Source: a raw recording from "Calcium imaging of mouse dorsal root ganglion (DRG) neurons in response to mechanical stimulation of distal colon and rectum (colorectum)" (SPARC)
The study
The authors removed mouse colorectum with its spinal nerves and attached dorsal root ganglia (DRGs), kept them in warm Krebs solution, and recorded ganglion neurons while stimulating the colorectum mechanically, then chemically. The aim was to characterise how colorectal afferents respond to osmotic and inflammatory stimuli and in which ganglia they lie.

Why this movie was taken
It is one of many recordings, collected ganglion by ganglion. This is the L5 DRG of a male mouse, 20.7 weeks old, zymosan group. VGLUT2 sensory neurons express the calcium sensor GCaMP6f (brighter when calcium rises); widefield. The file name suggests graded distension of the colorectum (probably 15 to 60 mmHg); onset times are not recorded. Only a small share of a ganglion's neurons serve the colon. Top: fluorescence as deposited, reduced in size. Bottom: same field, aligned, each spot's rise over baseline relative to its surroundings (black none, white 4%), lightly smoothed; it hides field-wide changes, and movement, focus shifts or debris can light it up. Rings or crescents there are probably dust. 175 frames, 0 to 34.8 s, one kept in 12, so brief events may be missed. Scale not recorded.

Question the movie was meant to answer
Do any neurons in this ganglion change their calcium signal during the recording, and if so which, when and for how long?

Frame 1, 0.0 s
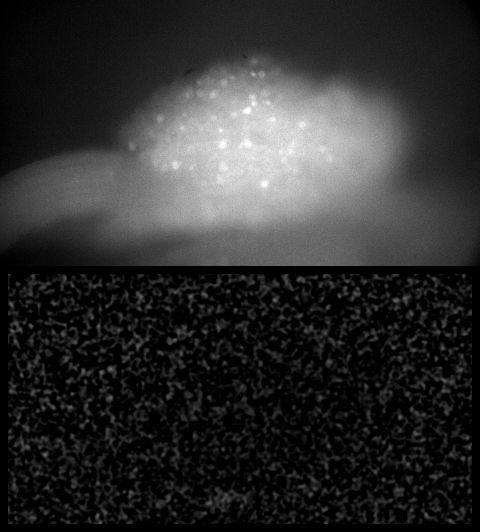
The L5 ganglion is at rest in this frame, with no neuron's calcium standing clearly above baseline. It houses pseudounipolar sensory neurons, each with one axon that splits into a branch to the periphery and a branch to the spinal cord. The smooth, faintly striated band leaving one end is probably the attached nerve or root, carrying those axons.

When distension stretches the colorectal wall, mechanosensitive endings depolarise and fire. Spikes travel up the nerve and can invade the soma, where voltage-gated channels admit calcium and GCaMP6f brightens. The soma therefore reports activity that began in the gut. In mice, pelvic colorectal afferents lie mostly in L6–S1, so few responders are expected in L5, though zymosan is known from other work to sensitise such afferents.

A few dozen round somata stand out from the diffuse glow of deeper, out-of-focus tissue. Their brightness probably reflects differences in sensor expression, depth or resting calcium, and one frame cannot show firing. The rise map contains only fine speckle, as strong off the ganglion as on it, and none of the bright somata has a matching spot. Silence here is expected whether or not these cells serve the colon, so this frame is the reference for later change.

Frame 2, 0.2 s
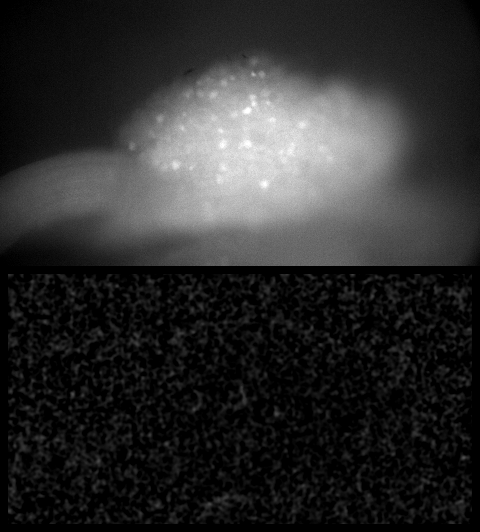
The L5 neurons remain at rest: over these 0.2 s no soma shows a calcium rise that stands convincingly above the noise. The same bright cell bodies keep their places and relative brightness. In the rise map, two faint crescents and one weak spot appear over the middle of the ganglion. The crescents lack the filled, round shape of a soma and are probably dust or a slight tissue shift. The spot is barely stronger than the speckle and would have to persist and brighten over a cell body to count as a response.

The interval is long enough for GCaMP6f to begin reporting a burst of spikes, since in other neurons its signal rises within tens to a few hundred milliseconds. A strong volley reaching these somata would therefore probably have begun to show. A single spike could still be lost in the widefield glow, and distension may not have started, so this silence does not identify any cell as unresponsive.

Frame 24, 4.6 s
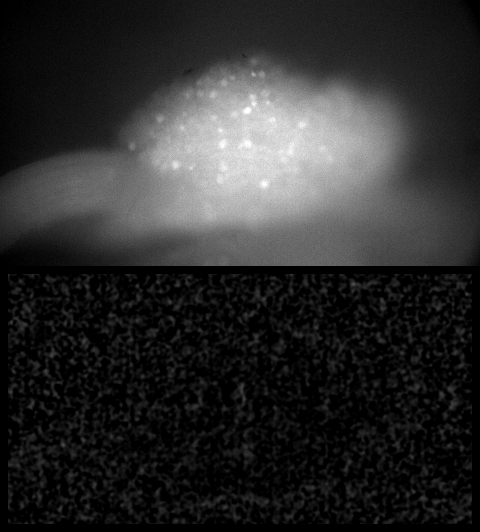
The L5 neurons stay quiet through 4.6 s, with no soma showing a calcium rise that grows or holds above the noise. The weak spot noted at 0.2 s has gone, so it was probably noise. One crescent persists over mid-ganglion without filling in or brightening, which fits dust or slight tissue movement better than a firing cell body. A faint, diffuse patch below it comes and goes at about speckle level and has no clear soma outline.

Over these seconds, sustained firing strong enough to load a soma with calcium should have been visible. The visible somata therefore show no strong ongoing discharge, even in this zymosan-group animal. That does not argue against sensitisation, which can lower the threshold or enlarge the response to stretch without making an afferent fire at rest. Distension may not have begun, may still be below threshold, or may be driving afferents housed in other ganglia. Isolated spikes could also go undetected.

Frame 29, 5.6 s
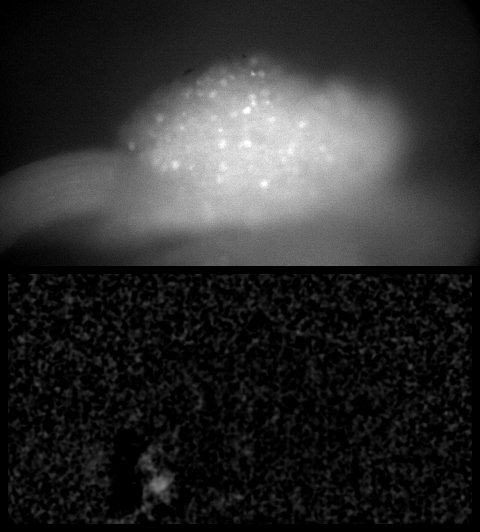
The L5 neurons still show no convincing calcium response, but the tissue that holds them has begun to move. From about 5.4 s the focused somata start to slide together toward the nerve, by a few hundredths of a soma diameter at 5.6 s, as if the nerve were being drawn taut.

The most obvious sign lies where the nerve or root joins the ganglion. An irregular bright patch appears there beside a sharply darkened strip, below the main cluster of focused somata. A deep, out-of-focus neuron could blur into a broad glow as it loads with calcium, but it should brighten around one centre. This patch is lobed, covers no distinct cell body, and loses signal on one side as it gains on the other. That pairing, arriving just as the ganglion moves, fits tissue that shifts differently from the somata.

The colorectum is still attached through its nerves, so the start of a distension step could tug on this junction. Bath flow or handling could do the same. A neural origin would gain support if the patch settled into a fixed, round spot and decayed in place.

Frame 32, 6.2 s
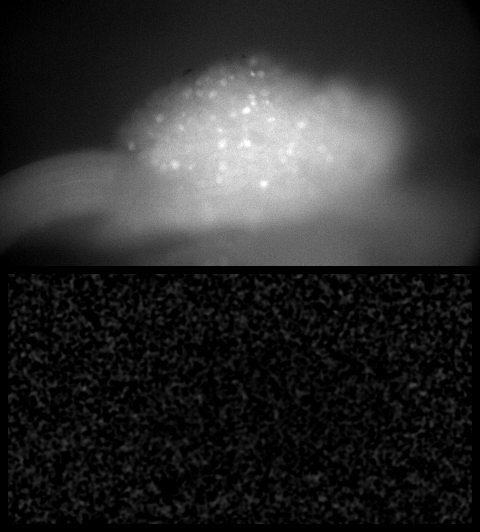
The L5 neurons are still quiet at 6.2 s, while the ganglion settles into a displaced position. The focused somata slid together toward the nerve until about 6.0 s and are still there at 6.2 s, shifted by roughly a tenth of a soma diameter, so the pull has become a hold.

The disturbance where the nerve or root meets the ganglion has faded in the meantime. The bright patch and its dark partner are both there at 5.8 s, weaken together by 6.0 s and are almost gone at 6.2 s. The patch never became a round spot, so the test set at 5.6 s weighs against a neuron: calcium being cleared from a soma would explain the fading but not the matching recovery of the dark strip. The junction probably lags behind the somata and then catches up.

The mid-ganglion crescent disappears as the somata reach their new position, which fits dust misaligned by the shift. A sustained pull is what a held distension would exert through the nerve, though the cause is not recorded. No soma is left glowing, so neither the tug nor the first moments of the hold evoke detectable firing.

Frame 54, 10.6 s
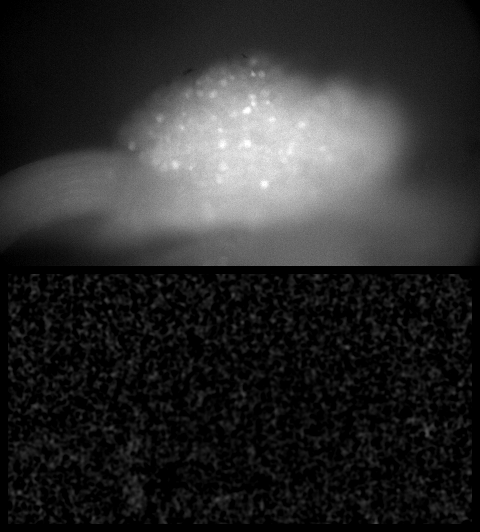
The L5 neurons remain quiet through 10.6 s while the ganglion completes its first held pull. The focused somata stay about a tenth of a soma diameter nearer the nerve until 10.2 s, then most of that shift reverses by 10.6 s.

The hold lasts nearly 5 s. Earlier work on this kind of preparation distended the colorectum in computer-controlled 5-s steps of 15, 30, 45 and 60 mmHg (PMC6513768), and another distension recording of this ganglion starts and ends a shift at about the same times. The pull is therefore probably the first distension step, transmitted along the nerve. No cell body shows a calcium rise that builds and decays in place, so a low-pressure stretch brings no detectable volley to the focused somata. That is expected for most of them, because few serve the colon.

The base of the ganglion near the nerve moves on a less regular schedule. A faint, ragged glow shows there at 7.6 and 8.4 s, is lost in the speckle at 9.2 and 9.8 s, and returns on release at 10.6 s. It overlies no focused soma and has a darker neighbour at 7.6 and 10.6 s, so uneven tissue movement fits better than a bursting neuron.

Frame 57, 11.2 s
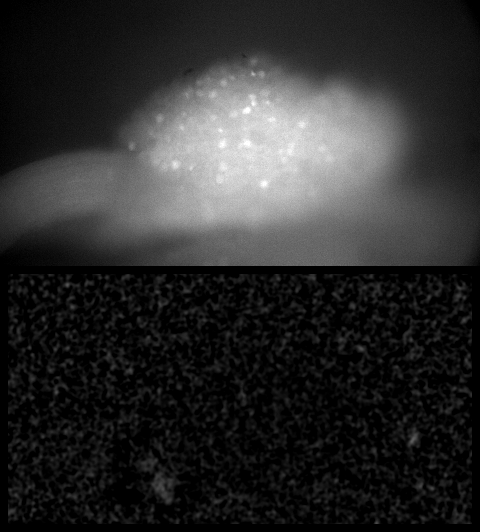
The L5 neurons stay quiet through 11.2 s: no focused soma develops a calcium rise after the release of the first pull, so there is no sign of an afferent discharge to the return of the colorectal wall either. The focused somata hardly move in this interval, which makes a hidden response in them unlikely.

The tissue at the base of the ganglion, by the nerve or root, shifts again on its own. Its glow holds its place to 10.8 s, then by 11.0 s lies further in toward the ganglion, and it strengthens at 11.2 s. The darkening has swapped sides: it lay on the ganglion side at 10.6 s and now lies on the nerve side, close to where the glow had been. A soma filling with calcium brightens and fades in place, so this reversal makes a deep bursting neuron much less likely. A fluorescent edge rocking back and forth explains it better, and because the somata are still, the rocking is local to the junction.

The speck beyond the far edge shifts and brightens too. It lies off the ganglion, so drifting debris or moving bath fluid is its likeliest source.

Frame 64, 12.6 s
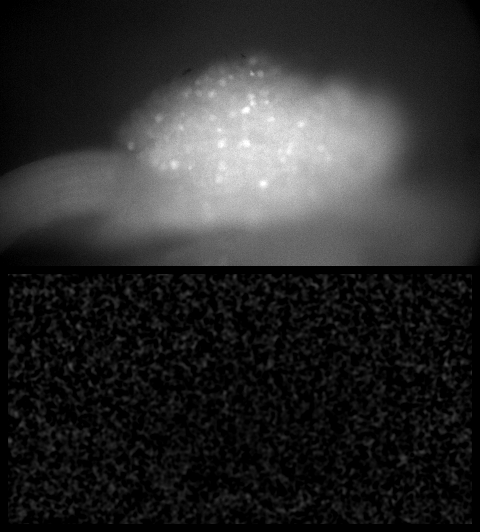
The L5 neurons remain quiet through 12.6 s, with no soma showing a calcium rise, as a second pull on the ganglion begins. From about 12.0 s the focused somata slide together toward the nerve, and by 12.6 s they have passed the position they held during the first pull. It starts roughly 6.5 s after the first, a regular spacing that suits a timed distension protocol better than bath flow or spontaneous gut contraction.

The base responds as before. Its glow is clear at 11.4 s, lost by 11.6 s, and back faintly at 12.2 and 12.4 s on the ganglion side, as the pull starts. It is gone again at 12.6 s. The speck beyond the far edge is already gone at 11.4 s. The earlier glow drops from clear to nearly undetectable within a few tenths of a second, whereas GCaMP6f in DRG somata usually takes 1–2 s to return to baseline (PMC6513768), which adds to the case against a deep neuron.

The stretch is only beginning here, so the absence of a response so far says little about this step.

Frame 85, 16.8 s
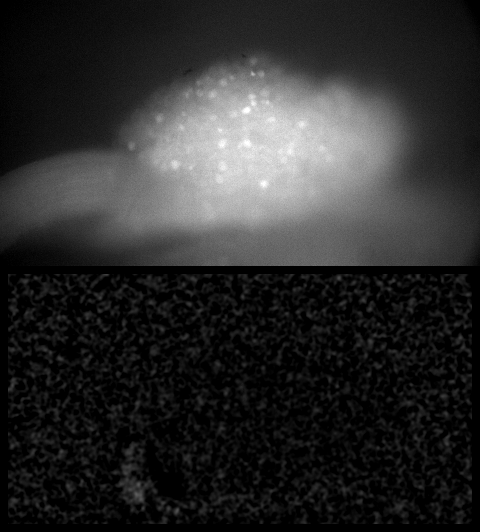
One site low in the ganglion now brightens like a neuron, while the focused somata stay quiet. A compact, soma-sized spot near the lower margin begins to rise at about 13.8 s, is clear by 14.2 s, peaks near 15.2 s about 1% above its surroundings, and is still raised, more weakly, at 16.8 s. It grows in place while the ganglion is steady, and it lacks the dark partner seen at the base.

In another recording of this ganglion, apparently at a different focal layer, the same spot flashes more strongly. That makes a real sensory neuron, blurred here by depth, the likeliest source. It probably fires repeatedly, since the signal lasts longer than a single calcium transient.

The pull toward the nerve is complete by about 12.8 s, roughly twice as large as the first, and is held to 16.6 s. It is released by 16.8 s, with the base glow on the nerve side of a dark strip. If this is the second distension step, the neuron starts about 1.5 s into it. A high-threshold afferent could do that, but so could irregular ongoing discharge.

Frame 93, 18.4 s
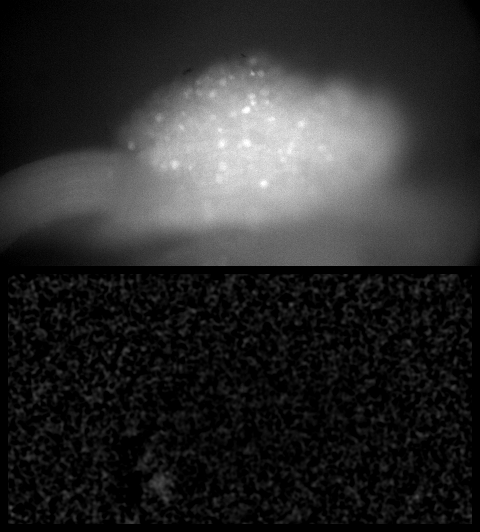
The low-ganglion neuron stays active after the pull is released, then falls silent. Its spot brightens a second time to about 1% at 17.2 to 17.4 s, drops quickly by 17.6 to 18.0 s and is near baseline by 18.4 s. It kept its place on the ganglion when the tissue jumped back at 16.8 s. Fixed dust would appear or vanish with such a jump, so a calcium signal is the better reading. Outlasting the stretch by about a second fits GCaMP6f clearance or a short after-discharge, but also activity unrelated to the gut.

No focused soma joins it. The somata hold steady from 17.0 to 18.2 s and then, at 18.4 s, start to slide toward the nerve again, about 6.5 s after the previous pull began.

The tissue at the base rocks as before. Its glow starts on the nerve side, lies further toward the ganglion and fades by 17.4 to 17.6 s, and is lost at 17.8 and 18.2 s. At 18.4 s it returns on the ganglion side with the darkening toward the nerve, the arrangement seen when earlier pulls began. That strengthens the rocking-edge explanation for this separate glow.

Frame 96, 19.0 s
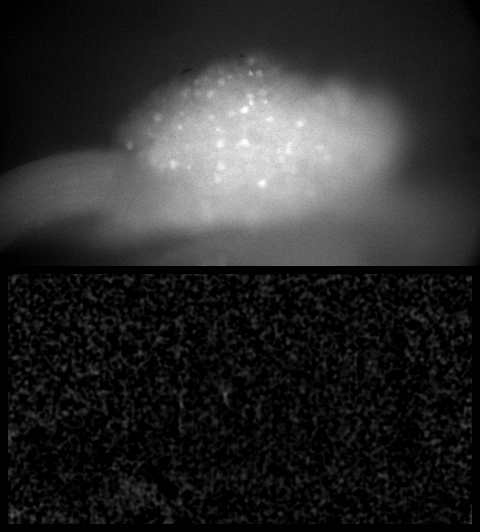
The L5 neurons are quiet again through 19.0 s: the low-ganglion site has returned to baseline and no focused soma brightens. The ganglion is meanwhile drawn toward the nerve a third time. Most of the slide happens between 18.4 and 18.6 s and is then held, at about a quarter of a soma diameter from rest, more than in either earlier pull. Pulls that grow at regular intervals are what rising distension steps would produce.

The base moves with the onset and then separately. Its glow peaks on the ganglion side at 18.6 s, fades at 18.8 s, and at 19.0 s lies faintly on the nerve side with darkening toward the ganglion. This last reversal occurs while the somata barely move, so the junction probably also tilts, deforms or catches up late.

Two thin, faint streaks appear over mid-ganglion at 18.6 s and persist to 19.0 s. They emerge with the shift and do not fill a round soma, so dust misaligned by the movement explains them better than calcium entry. If this is the third pressure step, its onset brings no fast volley to the focused somata.

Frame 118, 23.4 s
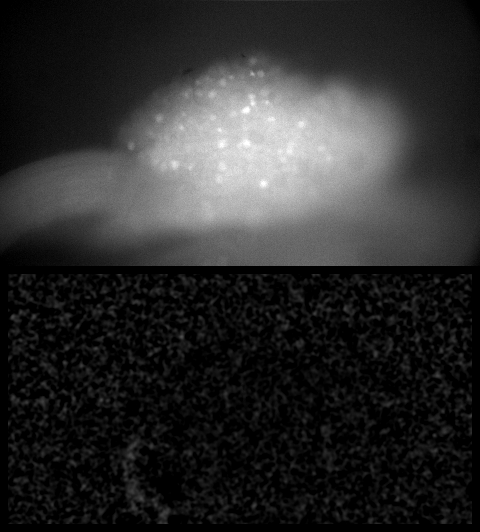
The focused L5 somata remain quiet through 23.4 s, with no cell body showing a calcium rise that builds and decays in place during the third hold. The low-ganglion neuron may stir briefly around 21.4 to 22 s, but its signal is weaker than in the second hold and only modestly above the noise, so I would not call it a response.

The ganglion keeps its displaced position to 23.2 s, creeping slightly further toward the nerve, and returns almost completely by 23.4 s, all focused somata together. The hold lasts nearly 5 s, like the two before it, and the abrupt return fits a released pressure step better than smooth muscle relaxing. Two thin crescents over mid-ganglion last throughout and vanish with the return. Signal tied to tissue position fits fixed dust much better than firing.

A faint band along the nerve's upper margin during the hold shows that the nerve is displaced with the ganglion. At 23.4 s a curved glow borders a darkened area at the base, on the nerve side, as at the earlier releases. If the third pressure was reached, it drove no focused soma detectably.

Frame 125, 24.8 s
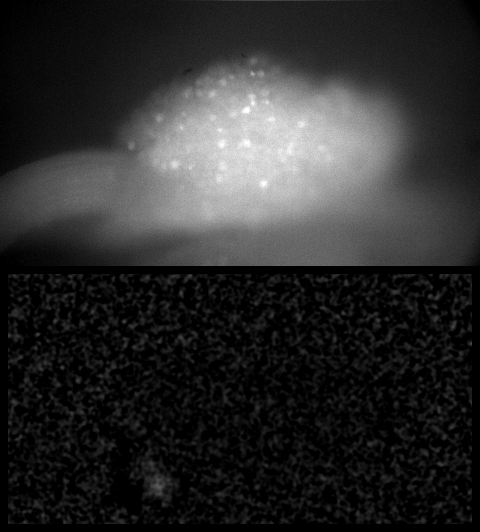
The L5 neurons remain quiet through 24.8 s, with no soma gaining calcium, in the pause after the third pull. The focused somata stay at their resting position throughout, so this is one of the cleaner intervals in which to look for a delayed response, and none appears.

The tissue at the base by the nerve or root moves while they are still. Its curved glow, with darkening toward the ganglion, is brightest at 23.6 s, weakens at 23.8 s and is nearly lost by 24.0 to 24.2 s. A broader glow emerges faintly at 24.6 s and clearly at 24.8 s on the ganglion side, with the darkening now toward the nerve. The later patch is rounder and could pass for a deep neuron if seen alone, but its dark partner and the repeat of the 18.4 s arrangement favour a rocking edge.

That arrangement accompanied the start of the earlier pulls, and it returns about 6.5 s after the last one began. The junction is probably responding first to a new tug along the nerve that has not yet displaced the somata measurably.

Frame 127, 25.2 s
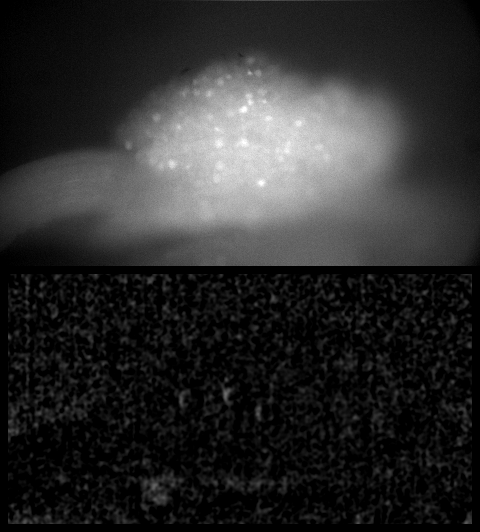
The L5 neurons remain quiet through 25.2 s as the ganglion is pulled toward the nerve a fourth time, the farthest yet. The focused somata travel about a third of a soma diameter within 0.4 s, with most of it done by 25.0 s. The pull again begins about 6.5 s after the one before. Four pulls at regular intervals, each larger than the last, match the graded distension named in the file far better than handling, bath flow or spontaneous contraction, so this is probably the highest pressure step.

The glow at the base strengthens on the ganglion side to 25.0 s, then weakens by 25.2 s as its dark partner largely fills back in, the paired behaviour of a moving edge. Thin crescents appear over mid-ganglion, two at 25.0 s and three at 25.2 s, all similarly oriented and none filling a soma. They again fit fixed dust misaligned by motion. A faint band along the nerve's upper margin shows that the nerve is displaced too.

Only about 0.2 s has passed since most of the pull, and spikes must still travel from the gut, so the lack of a volley says little yet.

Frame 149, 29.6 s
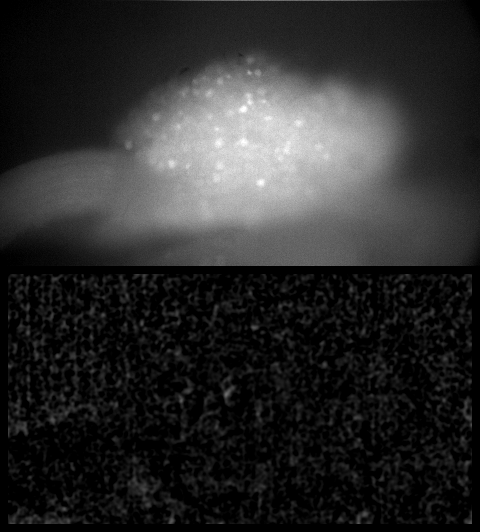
The focused L5 neurons stay quiet through 29.6 s, although the ganglion is held at its greatest displacement, nearly 0.4 of a soma diameter from rest, for more than four seconds. If this is the highest pressure step, it is noxious to a mouse (above 20 mmHg in PMC6513768), and high-threshold afferents serving the gut should be firing. None of the visible somata loads with calcium detectably, and the low-ganglion site seen at 15 s gives no clear signal.

The somata keep creeping slightly toward the nerve, and at 29.6 s the pull shows no measurable easing. The crescents over mid-ganglion persist without filling in, as in the third hold. Faint extra specks and streaks come and go with the same hold, so movement could hide a small response here.

The nerve is displaced too: a faint band runs along its upper margin with darkness beneath. Calcium entering active axons should brighten the nerve's interior, so a shifted edge fits better. The tissue at the base moves on its own schedule, its glow fading by 26.6 s, returning at 27.4 s and weakening again while the somata hold still.

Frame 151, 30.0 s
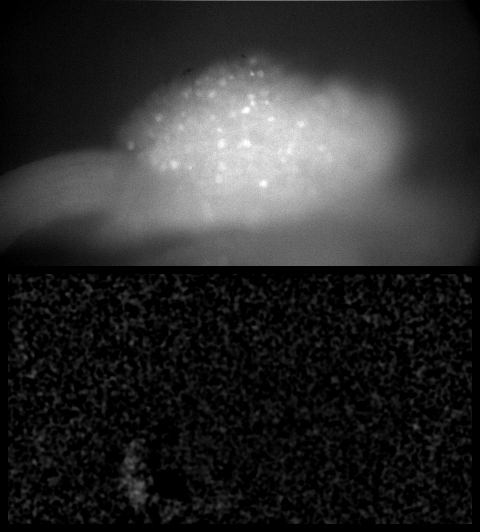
The L5 neurons remain quiet through 30.0 s as the pull toward the nerve is released. The focused somata recover about three quarters of their displacement by 29.8 s and still lie slightly toward the nerve at 30.0 s. The hold was still at full extent just before, and it lasted nearly 5 s like the earlier ones, so this abrupt release fits the end of a pressure step. Colonic smooth muscle usually relaxes more slowly, and earlier work in this kind of preparation kept nifedipine in the bath (PMC6513768), which would suppress contraction.

The mid-ganglion crescents shrink to a trace and then disappear, and the band along the nerve's upper margin is lost too, so these signals follow tissue position rather than calcium clearance. The base swings the other way: its glow brightens at 29.8 s on the nerve side of a dark strip and is still clear at 30.0 s, the arrangement that accompanied the earlier releases.

No soma is left glowing once the tissue moves back. Calcium loaded by strong firing during the hold should have outlasted the movement, so this argues against a strong response hidden by the displacement in the focused somata.

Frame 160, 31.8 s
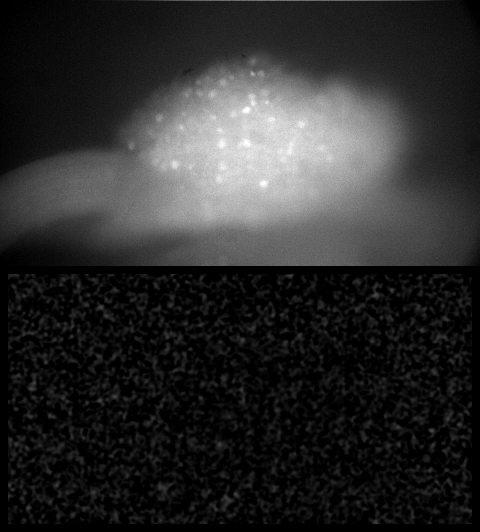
The L5 neurons remain quiet through 31.8 s, and the tissue settles after the release. The focused somata creep the last small distance away from the nerve until about 31 s and then stay put. The glow at the base and its dark partner are almost gone by 30.4 s. A faint trace returns on the nerve side around 31.2 to 31.4 s and is lost again, with no swing to the opposite side. No crescents or nerve-edge band return, so these signals again disappear once the ganglion is still.

This calm makes the silence more informative, because little movement is present to hide or mimic a response. GCaMP6f in DRG somata usually takes 1–2 s to return to baseline (PMC6513768), so a strong volley late in the fourth hold should have left calcium in a soma, yet none stands out. A rise of about 5% in a focused soma would almost certainly have been noticed, one of 2% often missed. The visible neurons were therefore probably not strongly driven, although a few spikes, or steady firing already included in the baseline, could still be missed.

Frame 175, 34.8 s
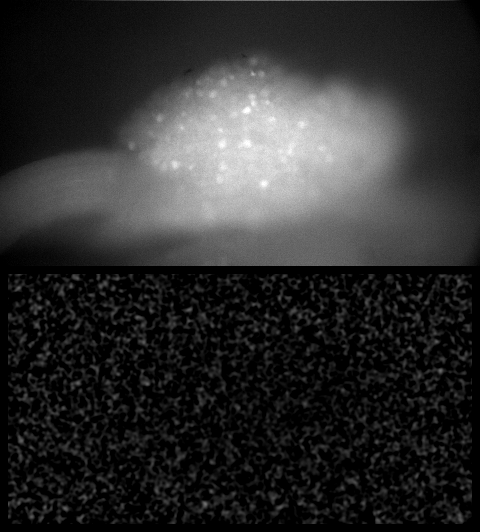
The focused L5 neurons end the recording as they began, with no convincing calcium rise. Faint glows at the nerve-ganglion junction at 32.4, 32.8 and 33.8 s barely exceed the speckle and cover no clear cell body. At 34.4 s the base swings once more, its glow on the ganglion side of a dark strip, and this is gone by 34.8 s while the somata hardly move. It begins no pull, so the junction also rocks by itself. The stronger speckle at 34.8 s extends off the ganglion, so it is not neuronal.

Across 34.8 s, two kinds of change stand out. The ganglion was pulled toward the nerve four times, farther each time, at regular intervals; this probably reports four distension steps reaching it through the nerve. One blurred neuron low in the ganglion brightened by about 1% from about 14 to 17.5 s, and it did not respond clearly to the larger pulls that followed, so its link to the gut is uncertain.

Most visible neurons therefore probably do not serve the colorectum. In earlier work only 0.9% of lumbosacral colorectal afferents lay in L5, nearly all the rest in L6 and S1 (PMC6513768). One ganglion cannot show whether zymosan sensitised these afferents.

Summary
The L5 DRG houses pseudounipolar sensory neurons. If stretch of the colorectum makes their endings fire, spikes that invade the soma admit calcium and GCaMP6f brightens. In this movie, no focused soma showed a convincing rise between 0 and 34.8 s. One blurred site low in the ganglion did brighten, by about 1%, from about 14 to 17.5 s.

The strongest event was mechanical. The whole ganglion was pulled toward the nerve four times, from about 5.5 to 10.3 s, 12.2 to 16.7 s, 18.5 to 23.3 s and 24.9 to 29.7 s. Each hold was larger than the last, rising from about a tenth to nearly 0.4 of a soma diameter. Their equal spacing and length match the 5-s steps of 15, 30, 45 and 60 mmHg used earlier in this kind of preparation (PMC6513768), and another distension recording of this ganglion moves at about the same times. The pulls are therefore probably the distension steps. At the junction with the nerve, a ragged glow paired with darkening rocked as pulls began and ended, and sometimes in between. Crescents over mid-ganglion followed tissue position and are probably dust.

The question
One neuron probably changed its calcium. A soma-sized spot near the lower margin rose from about 13.8 s, peaked near 15.2 and 17.2 s, and was near baseline by 18.4 s. It grew while the tissue was still and kept its place through the release at 16.8 s, so movement does not explain it. The same site flashes in other recordings of this ganglion. Whether distension drove it is unclear: it began about 1.5 s into the second pull, outlasted it, and did not respond clearly to the larger third and fourth. Irregular ongoing activity is at least as likely.

Strong responses in the focused somata are unlikely, most clearly in the still periods such as 30.4–31.8 s. A rise of about 5% would have been noticed; one of 2% would often have been missed. The movie cannot exclude a few spikes, deep neurons, steady firing already in the baseline, or small responses hidden by motion. So few responders fits L5, which held 0.9% of lumbosacral colorectal afferents in earlier work (PMC6513768). It does not show any effect of zymosan.

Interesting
1. The ganglion's displacement grows roughly in proportion to the nominal pressures, so the tissue itself may record when each step began. I am confident of the graded pulls, fairly confident of the cause. Recording colorectal pressure alongside would test it.

2. The low-ganglion neuron may be an afferent with ongoing discharge, perhaps sensitised, or one unrelated to the gut. This is open. Refocusing on it, recording a long baseline, and repeating the steps in random order would show whether it follows pressure.

3. Pulling the ganglion evoked no detectable calcium rise in the focused somata, although cultured sensory somata can respond to direct mechanical force. The strain may be too small, or buffered by surrounding tissue; this is speculative. Calibrated pulls on the nerve, followed by high potassium to confirm that the cells can respond, would test it.

